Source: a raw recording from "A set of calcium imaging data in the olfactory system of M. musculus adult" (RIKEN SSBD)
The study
In vivo two-photon GCaMP imaging at several levels of the adult mouse olfactory system, comparing activity during nasal airflow and during odors at several dilutions. Narrow strips were scanned at about 28 Hz to follow single sniff cycles.

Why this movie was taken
It is one trial of a concentration series with acetophenone and guaiacol mixtures and a blank. The mouse is tracheotomized, with artificial sniffing (one cycle per 0.6 s, inferred). GCaMP3 reports calcium in olfactory bulb mitral/tufted cells, inferred to be dendrites in glomeruli. Odor: mixture containing acetophenone, 1:100 (from the file label; proportions unknown). Both panels show the same 509 x 24 µm strip, 0.66 µm per displayed pixel. Top: fluorescence (gray). Bottom: dF/F against the mean of 48-53 s; black no change, red +30%, yellow +80%, white +150% or more, blue -25%, cyan -50%. 207 frames, 0.106 s apart, each the mean of 3 scans, from 48.0 to 69.8 s of a 73 s recording. Odor time is not recorded; onset near 55 s is inferred from sampled trials of the series. No motion or bleaching correction; detector offset not subtracted.

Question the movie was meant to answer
Does mitral/tufted calcium change around odor delivery, and if so where along the strip, in which direction and with what time course?

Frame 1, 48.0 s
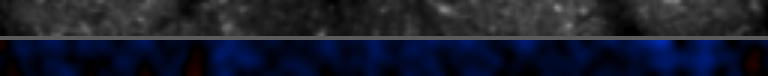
Mitral and tufted cells, the olfactory bulb's output neurons, are at rest here, before the inferred odor onset. Each normally sends an apical dendrite into one glomerulus, where its tuft receives glutamate from sensory axons sharing one odorant receptor, while periglomerular and short-axon cells shape that input by inhibition. Depolarization and spiking let calcium into the dendrites, and GCaMP3 reports it, with a lag of a few hundred milliseconds. The strip probably crosses several glomeruli: finely textured, brighter neuropil with a few bright spots, perhaps dendrites or small somata, is divided by darker gaps that could be glomerular borders or vessels.

Because the mouse is tracheotomized, artificial sniffing sets nasal airflow, which alone can drive some sensory neurons mechanically. The trial asks which glomeruli a strong acetophenone-containing mixture excites or suppresses on top of that rhythm.

Calcium now sits slightly below the pre-odor average along most of the strip, with only tiny patches above it. This shallow, widely shared dip could be the low phase of a sniff-locked rhythm, a slow drift in spontaneous activity, or slight focus movement; one frame cannot separate them. No glomerulus stands out as active, so this is resting tone.

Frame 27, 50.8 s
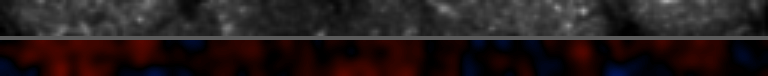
Mitral and tufted cells remain in pre-odor resting activity, but their calcium already follows a regular, shared rhythm. After the first dip it rises above average within about 0.2 s, and then repeats: peaks near 48.3, 48.9, 49.5, 50.0 and 50.7 s, with troughs at 48.6, 49.2, 49.8 and 50.4 s. Each swing is only about 4-7% either side of the mean, and it appears in every stretch of neuropil, so none counts as a discrete response.

Five cycles spaced 0.6 s apart match the artificial sniff and rule out slow drift as the main cause. Airflow itself probably excites sensory axons on each cycle; in other mice, sensory axons and many mitral and tufted cells lock to the sniff without added odor (PMC7378796). The darker gaps barely follow the neuropil, which argues against a uniform brightness change. Axial movement locked to the airflow pump cannot be excluded. This sniff-locked background is what an odor response must exceed.

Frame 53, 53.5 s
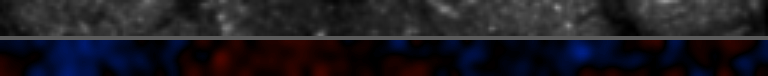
Mitral and tufted cells remain in pre-odor activity, still pulsing together about every 0.6 s, but one stretch briefly breaks from the group. In the roughly 80 µm of neuropil just past the first dark gap, the trough at 52.1 s is deeper than elsewhere (about -9%), and at 53.1 s its expected rise fails, so calcium stays down near -10% at 53.3 s while the other stretches complete a normal cycle. It is back above baseline by 53.5-53.6 s, when the neuropil before the gap is in its own small dip.

This looks like a skipped beat in one unit on top of a shared rhythm. Its size fits a single glomerulus, whose mitral and tufted dendrites share one receptor channel and so can fluctuate together. A weaker sensory volley on that cycle, or local inhibition, could cause the skip. A failure confined to one unit argues against uniform focus drift, though uneven tissue movement remains possible. Nothing is sustained, so there is still no odor response.

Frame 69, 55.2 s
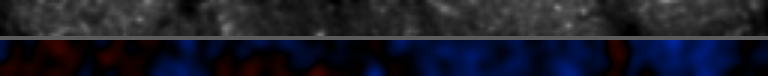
Mitral and tufted cells still show no odor response; they keep pulsing on the same 0.6 s cycle as before. Calcium dips along nearly the whole strip at 54.0 s, recovers at 54.3 s, sags at 54.6 s and rises at 54.9 s in every stretch except the neuropil beyond the last dark gap, which skips this beat and slides to about -8%. The swing has grown only slightly, and only in the roughly 80 µm past the first dark gap, which reaches about +10% on average at 54.9 s and is back near zero by 55.2 s, when the farther half sits slightly low.

The steady period supports sniff-locked drive, probably from airflow-sensitive sensory axons. The 54.9 s rise matches the preceding beats in timing and nearly in size, so it need not be a first odor-bearing sniff. GCaMP3 decays over several hundred milliseconds and should flatten such fast cycles, so the underlying drive is probably more strongly modulated than the small calcium swings suggest; pump-locked axial movement could still add to them.

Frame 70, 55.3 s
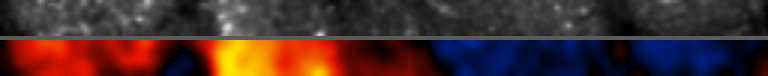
Mitral and tufted cells in the near half of the strip are now abruptly excited, in what is probably the start of the odor response. Within about 0.1 s, calcium climbs from near baseline to an average of about +55% across some 80 µm of neuropil just past the first dark gap, strongest at about +70% beside the gap. The stretch before the gap rises too, but only to about +20%, with patches near +40%. The gap itself stays near baseline, so these are probably separate glomeruli.

Their rises may not have the same cause. In this series' blank trial, the stretch before the gap jumps to about +50% at this same moment, while the neuropil past the gap hardly changes. The smaller rise is therefore probably a response to the airflow switch or to residual odor in the line, and only the larger one needs the mixture.

Such a steep rise suggests that many tufts depolarize and fire together as odor reaches the sensory axons. The bright spots gain intensity in place, which argues against movement through focus. The far half stays slightly low but was already low at 55.2 s. Persistence over further sniffs is untested.

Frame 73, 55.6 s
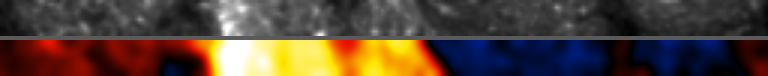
Mitral and tufted cells in a second unit have now joined the response, about 0.1 s behind the first. Calcium in the 80 µm stretch past the first dark gap climbs beyond +80% and reaches +150% beside the gap by 55.5 s. The next 70 µm of neuropil, barely above baseline at 55.3 s, passes +30% and then levels off near +70%. Its sharp, slanted outer edge stays fixed and follows a border in the neuropil, as expected if a glomerulus confines the signal. The lag probably reflects weaker or slower receptor drive; spread between glomeruli is less likely.

The stretch before the gap instead falls back to about +10%. The same brief rise and fall in the blank trial shows that this can happen without the mixture, so it is probably a switch transient.

The far half stays about 5-8% low. The previous shared beat peaked near 54.9 s, so another was due near 55.5 s, and both far stretches miss it. Early lateral inhibition from the active units could suppress that beat, as could altered airflow-driven input, but the neuropil beyond the last gap had already skipped the beat before onset, so chance remains possible. Less than one sniff cycle has passed.

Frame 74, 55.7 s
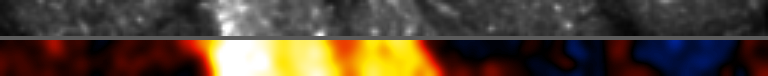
Mitral and tufted cells in the two responding units are holding high calcium while their surroundings drift back to baseline. The first unit averages about +125%, with slightly more of it near +150%, and the second edges up and evens out near +80%. The steep phase is therefore over, probably because GCaMP3's slow decay and continued firing now offset each other. The slanted outer border has not moved, so excitation is not spreading to the adjacent neuropil.

That neighboring neuropil, about 7% below average at 55.6 s, has returned to zero, leaving a small dip only beyond the last dark gap. Recovery while the active units are near their strongest argues against sustained lateral inhibition from them. The low period was not an ordinary sniff trough, however, because it ran through the time when the next 0.6 s peak was due. A brief inhibition or a sniff-driven input that failed for one cycle could explain it. The stretch before the first gap falls nearly to baseline, completing its transient. Persistence through the next sniff is still untested.

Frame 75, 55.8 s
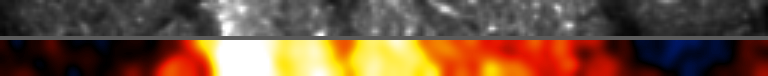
Mitral and tufted cells in the neuropil beyond the second unit are now excited too, about half a second after the first unit. Within 0.1 s, roughly 120 µm, from the slanted border to the last dark gap, climbs from near baseline to +30% or somewhat more, so this border separated early from late responders rather than responsive from silent neuropil. The whole stretch rises together, with no front advancing from the second unit, which favors its own sensory input over spillover. The width could hold more than one glomerulus.

Both earlier units step up as well, the first further toward +150% and the second beyond +80%. A shared upswing close to one 0.6 s cycle after onset fits a second odor-bearing sniff, with weaker receptors perhaps needing more accumulated odor; slow recruitment within one sniff remains possible. The neuropil beyond the last gap stays slightly low and the near end sits around baseline, so the excitation is regional. The rise in the first dark gap may be partly out-of-focus light from its neighbor.

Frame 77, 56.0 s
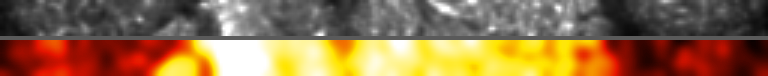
Mitral and tufted cells in the late-responding neuropil have nearly caught up with the second unit. Calcium in the stretch out to the last dark gap climbs from about +40% to about +85% within 0.2 s, erasing the contrast at the slanted border. The first unit holds near +130% on average, and at the indicator's display ceiling beside the gap, so the response is now growing by recruitment, probably as odor reaches receptors with weaker or slower drive.

Both flanks follow in the last 0.1-0.2 s: the near end reaches about +20% with its fine spots brightening in place, while the neuropil beyond the last gap swings from slightly low to about +14%. Such distant stretches rising together fit a shared sniff upswing carrying odor input better than spread. Both rises already exceed the pre-odor swings of roughly 5-8%, so they are probably the start of real responses, although one upswing cannot show whether they will last.

A small wedge of neuropil at the first gap reaches +80-90%, with a dimmer band separating it from the first unit, so its signal is probably its own rather than mainly out-of-focus light, as I suggested earlier.

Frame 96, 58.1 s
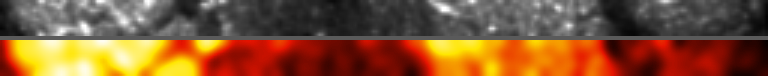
Mitral and tufted cells have handed the response over: the two earliest units are falling silent while the near-end neuropil becomes the strongest responder. After its first brief transient had ended, the near end rises sniff by sniff, from a first pulse near +50% at 56.3 s to +85% at 56.9 s and about +100% by 57.4 and 58.0 s. It is now driven strongly on each cycle, probably by odor.

The first and second units stay at or above about +100% until 57.1 s with only shallow pulsing, then drop below +20% by 58.1 s. The late neuropil remains active, so the slanted border now separates silenced from active cells. Odor is therefore probably still present, and the loss local: strongly driven sensory axons may adapt or reach depolarization block, or bulbar inhibition may build up. The gap wedge stays high beside the failing first unit, confirming its independence.

Near-end and late neuropil both pulse every 0.6 s, but the near end peaks about 0.2 s after the late neuropil, a third of a cycle. Before odor they peaked together, so odor has shifted their sniff timing apart. Beyond the last gap, pulses peak near +45% at 56.8 s and fade.

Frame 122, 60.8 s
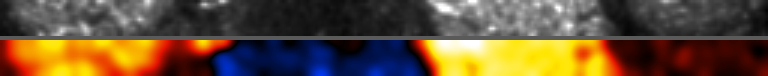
Mitral and tufted cells in the two earliest units have gone from excited to suppressed while their neighbors still respond. Their calcium slides below the pre-odor average by about 59 s and to roughly -8% by 60.8 s. The drop is shallow, but the 0.6 s rhythm these units showed before odor has also nearly vanished, which a small baseline drift would not explain. These cells have therefore probably lost airflow-driven input or firing too. Strong odor blocking their sensory axons could do this, as could inhibition by periglomerular or granule cells; elsewhere, suppressed mitral and tufted calcium nearly always came with reduced glutamate input (PMC8059884), which favors a loss of sensory drive.

The late neuropil pulses steadily, with peaks near +90-95% and troughs near +50-55% and no decline, so odor is probably still arriving. The near end keeps pulsing about 0.2 s later in each cycle, but its peaks shrink from about +100% to +80%, so it is adapting or receiving less drive. Most of the gap wedge fades by 60.4 s, leaving a small active patch, so it probably held two separate elements. Beyond the last gap, pulses weaken toward baseline.

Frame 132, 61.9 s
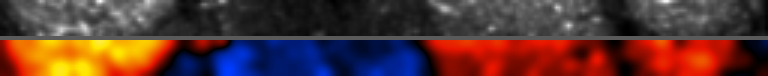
Mitral and tufted cells in the late neuropil are losing excitation while those beyond the last gap become active, in what is probably the end of odor delivery. The late neuropil completes one more pulse, from +49% at 61.1 s to about +84% at 61.4 s, then falls without a break to about +20% by 61.9 s. In this series' blank trial the near end jumps at 61.2 s just as it does at 55.2 s, so the stream probably switches back here. Here the near end reaches +80% at 61.7 s, more than its previous peak, and the same switch may contribute.

Beyond the last gap, calcium swings from about baseline at 61.1 s to nearly +30% by 61.5 s, dips to about +11% at 61.8 s, and is back near +27% by 61.9 s, so these cells are pulsing with the sniff. The rise begins while the late neuropil is also rising, so it is not simply release from that neighbor's inhibition; an offset response or weak drive as odor declines fits better. The small patch in the first gap fades to about +10%. The two earliest units remain suppressed, slightly deeper near -11 to -14% and with almost no rhythm, so whatever silences them has not lifted.

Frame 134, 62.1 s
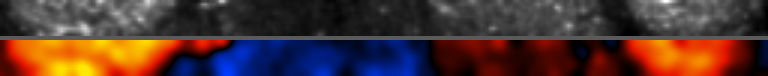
Mitral and tufted cells in the late neuropil have now almost stopped responding. Their calcium falls from about +20% to +7% in 0.2 s, and their bright spots dim nearly in place, so movement out of focus is an unlikely cause. After the 61.4 s peak, another sniff-driven rise was due near 62.0 s, but calcium kept falling. This is therefore a missed cycle rather than a deep trough, and the fall over about 0.7 s is compatible with GCaMP3 decay after firing drops.

Beyond the last gap, the cells instead reach about +43%, with cores above +50%. This is a second pulse, about 0.55 s after their first, so they are being driven on each sniff just as their neighbor fails. Loosened inhibition could add to this step, although it cannot explain the earlier onset; a response to declining odor also fits. The near end is in a sniff trough near +50%, so simultaneous loss of drive everywhere is unlikely. Weaker receptors losing drive first as odor clears remains possible, as does local adaptation. The two earliest units stay suppressed without rebound.

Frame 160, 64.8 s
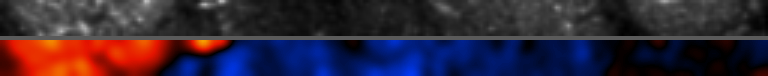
Mitral and tufted cells are ending the response almost everywhere except at the near end. The late neuropil reaches its pre-odor average by about 62.3 s and settles only 3-8% below it, with a small 0.6 s rhythm still present. Unlike the two earliest units, which sit near -13% with their rhythm nearly lost, these cells seem to have returned close to rest; so small a deficit could be drift, since some neuropil in the blank trial sinks as far.

Beyond the last gap, each sniff pulse is smaller than the last, from about +45% to +23%, +15% and +9%, and the stretch is near baseline by 64.2 s. That excitation was therefore a brief episode spanning a few sniffs, perhaps an odor-offset response; a smaller one follows at the same time in the 1:900 trial. It faded while its neighbor stayed silent, which weakens the disinhibition I proposed.

The near end pulses on, its peaks declining from +64% to about +40%, probably because its receptors are sensitive enough to follow lingering odor; persistent firing is also possible. The small patch in the first gap instead recovers to about +50%, near +75% at its core, and holds, which supports a separate input.

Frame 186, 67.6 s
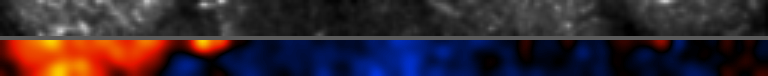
Mitral and tufted cells at the near end have stopped losing calcium and keep pulsing once per sniff. Their peaks stay near +35-43% at 65.3, 65.9, 66.4, 67.0 and 67.7 s, with troughs near +20-25%, so each 0.6 s cycle still drives them. The lack of net decline over these cycles, about 12 s after the response began, weakens my idea of odor simply clearing. In the 1:900 trial the same neuropil is back at baseline by about 64 s, so the persistence depends on odor strength. Odor held in the nasal mucosa, sustained receptor-neuron firing or a lasting bulbar state that amplifies airflow drive are all possible.

The small patch in the first gap holds near +50%, about +70% at its core, with little rhythm, again behaving as a separate element.

The first unit is beginning to recover. Its 0.6 s rhythm returns and each peak tops the last or matches it, from about -9% at 65.6 s to -5% and then +1% at 67.4 s; the drops between are sniff troughs. Its cells are therefore probably regaining airflow or residual odor drive. The second unit stays near -13% and flat. The late neuropil remains a few percent low but pulsing, and cells beyond the last gap only fluctuate around baseline.

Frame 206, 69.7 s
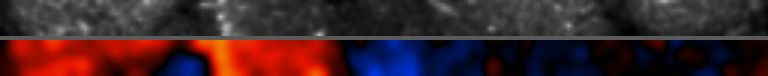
Mitral and tufted cells in the first-responding unit are becoming excited again, stepwise from sniff to sniff, after nearly ten seconds of suppression. Their pulses peak near +1% at 68.0 s, +10% at 68.5 s and +15% at 69.2 s, falling back to about zero between them, and at 69.7 s the whole 80 µm reaches about +27%, nearly +40% beside the gap. The spots brighten in place, which argues against movement, and the last pulse exceeds the unit's pre-odor swings.

This growth suggests that each sniff again drives these tufts through common sensory input. As odor declines, their axons may be emerging from depolarization block, or local inhibition may be lifting. In the 1:900 trial the same unit resumes large sniff-locked pulses from about 62.5 s, so recovery comes much sooner after weaker odor, as either idea predicts if less odor must clear. The second unit stays suppressed and without rhythm, so the two recover separately, and a simple block that outlasts odor longest in the strongest responder fits poorly.

The near end keeps pulsing, its troughs at 68.6, 69.1 and 69.7 s falling when the first unit peaks; the two are now nearly out of phase, though before odor they peaked almost together. The gap patch stays high.

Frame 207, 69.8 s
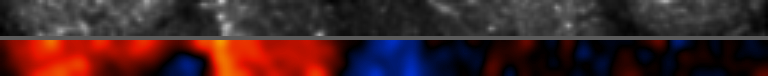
Mitral and tufted cells at the near end are just leaving their 69.7 s trough, while the first unit holds its re-excitation. Near-end calcium rises only from about +19% to +23% in 0.1 s, but the timing matches the next beat of its 0.6 s rhythm, so this is probably the start of another sniff-driven upswing. The first unit stays near +28%, about +40% beside the gap, at the peak of its largest pulse since suppression. One more frame cannot show whether its excitation will continue to grow.

The second unit remains near -12% and without rhythm, so whatever silences it is still local. The late neuropil is back around baseline, as it also is at other sniff peaks, which suggests that little of its small deficit remains.

The movie therefore ends before the circuit returns to rest. Neighboring units follow separate courses of excitation, suppression and recovery, probably reflecting receptor-specific input shaped by local inhibition, which calcium alone cannot separate.

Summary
Mitral and tufted cells relay odor input from the glomeruli; each glomerulus normally receives axons sharing one odorant receptor, and local interneurons shape the output. Before about 55 s, their calcium pulsed by about 5% every 0.6 s, the sniff period, nearly in step along the strip. At 55.3 s, the first unit past the first dark gap was abruptly excited, and the near end rose briefly. The second unit followed about 0.1 s later and the late neuropil about 0.5 s later, so by 56.0 s most of the strip was active. The near end then responded in its own right, pulse by pulse.

The first two units fell quiet by 58.1 s and below baseline by about 59 s, losing their sniff rhythm, while neighbors still pulsed. The late neuropil gave a steady pulse per sniff until 61.4 s, then stopped, as cells beyond the last gap became briefly active. The near end kept pulsing to the end. The first unit's rhythm returned from about 66 s and grew to about +28% by 69.8 s, while the second stayed suppressed. Receptor-specific drive, adaptation or block, and inhibition probably combine to produce these separate courses.

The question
Yes: mitral/tufted calcium changes strongly around odor delivery, in both directions. Excitation starts in the first unit (55.3 s), averaging about +130% and reaching +150% or more beside the gap, and recruits the second unit and late neuropil by 56.0 s. The near end peaks near +100% at 57.4-58.6 s and stays raised to 69.8 s. Cells beyond the last gap peak near +45% at 56.8 s and again at 62.0 s. The earliest units show shallow suppression, near -13% after 62 s.

The blank trial lacks these large responses, so most of the change is attributable to odor. It does show brief near-end rises of about 40-50% at 55.3 and 61.4 s, and weak pulsing (up to about +25%) between them in the first two units. Delivery therefore probably lasts from about 55.2 to 61.2 s, and the near end's first transient is not specific to the mixture. Drift of 5-10% in the blank limits readings of small negative changes. Exact odor timing, a sniff trace and repeats are missing, and the unsubtracted detector offset could distort amplitude comparisons.

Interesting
1. The most strongly excited cells become suppressed and lose their sniff rhythm while neighbors still respond. Their sensory axons may enter depolarization block, or inhibition may build up. The sequence is clear, the cause uncertain; elsewhere, such suppression usually came with reduced glutamate input (PMC8059884). Imaging axon calcium across dilutions, with and without local GABA receptor blockers, would separate these.

2. The near end and late neuropil peak together before odor, but during it the near end peaks about 0.2 s after the late neuropil, a third of a cycle, and it continues more than 14 s after response onset. Glomeruli may take different sniff phases under odor, with odor lingering in the mucosa; the persistence is absent after the 1:900 odor. The phase shift is clear in this trial, the reason for the persistence unsure. Recording sniff and odor concentration, varying sniff rate and pausing airflow after odor would test both.

3. The first unit is re-excited sniff by sniff from about 66 s without the second. After the 1:900 odor the same unit resumes strong pulsing near 62.5 s, as expected if block or inhibition lifts sooner when less odor must clear. The growth is clear, its end point unknown. Longer, repeated trials with simultaneous axon imaging would show whether sensory input returns first.

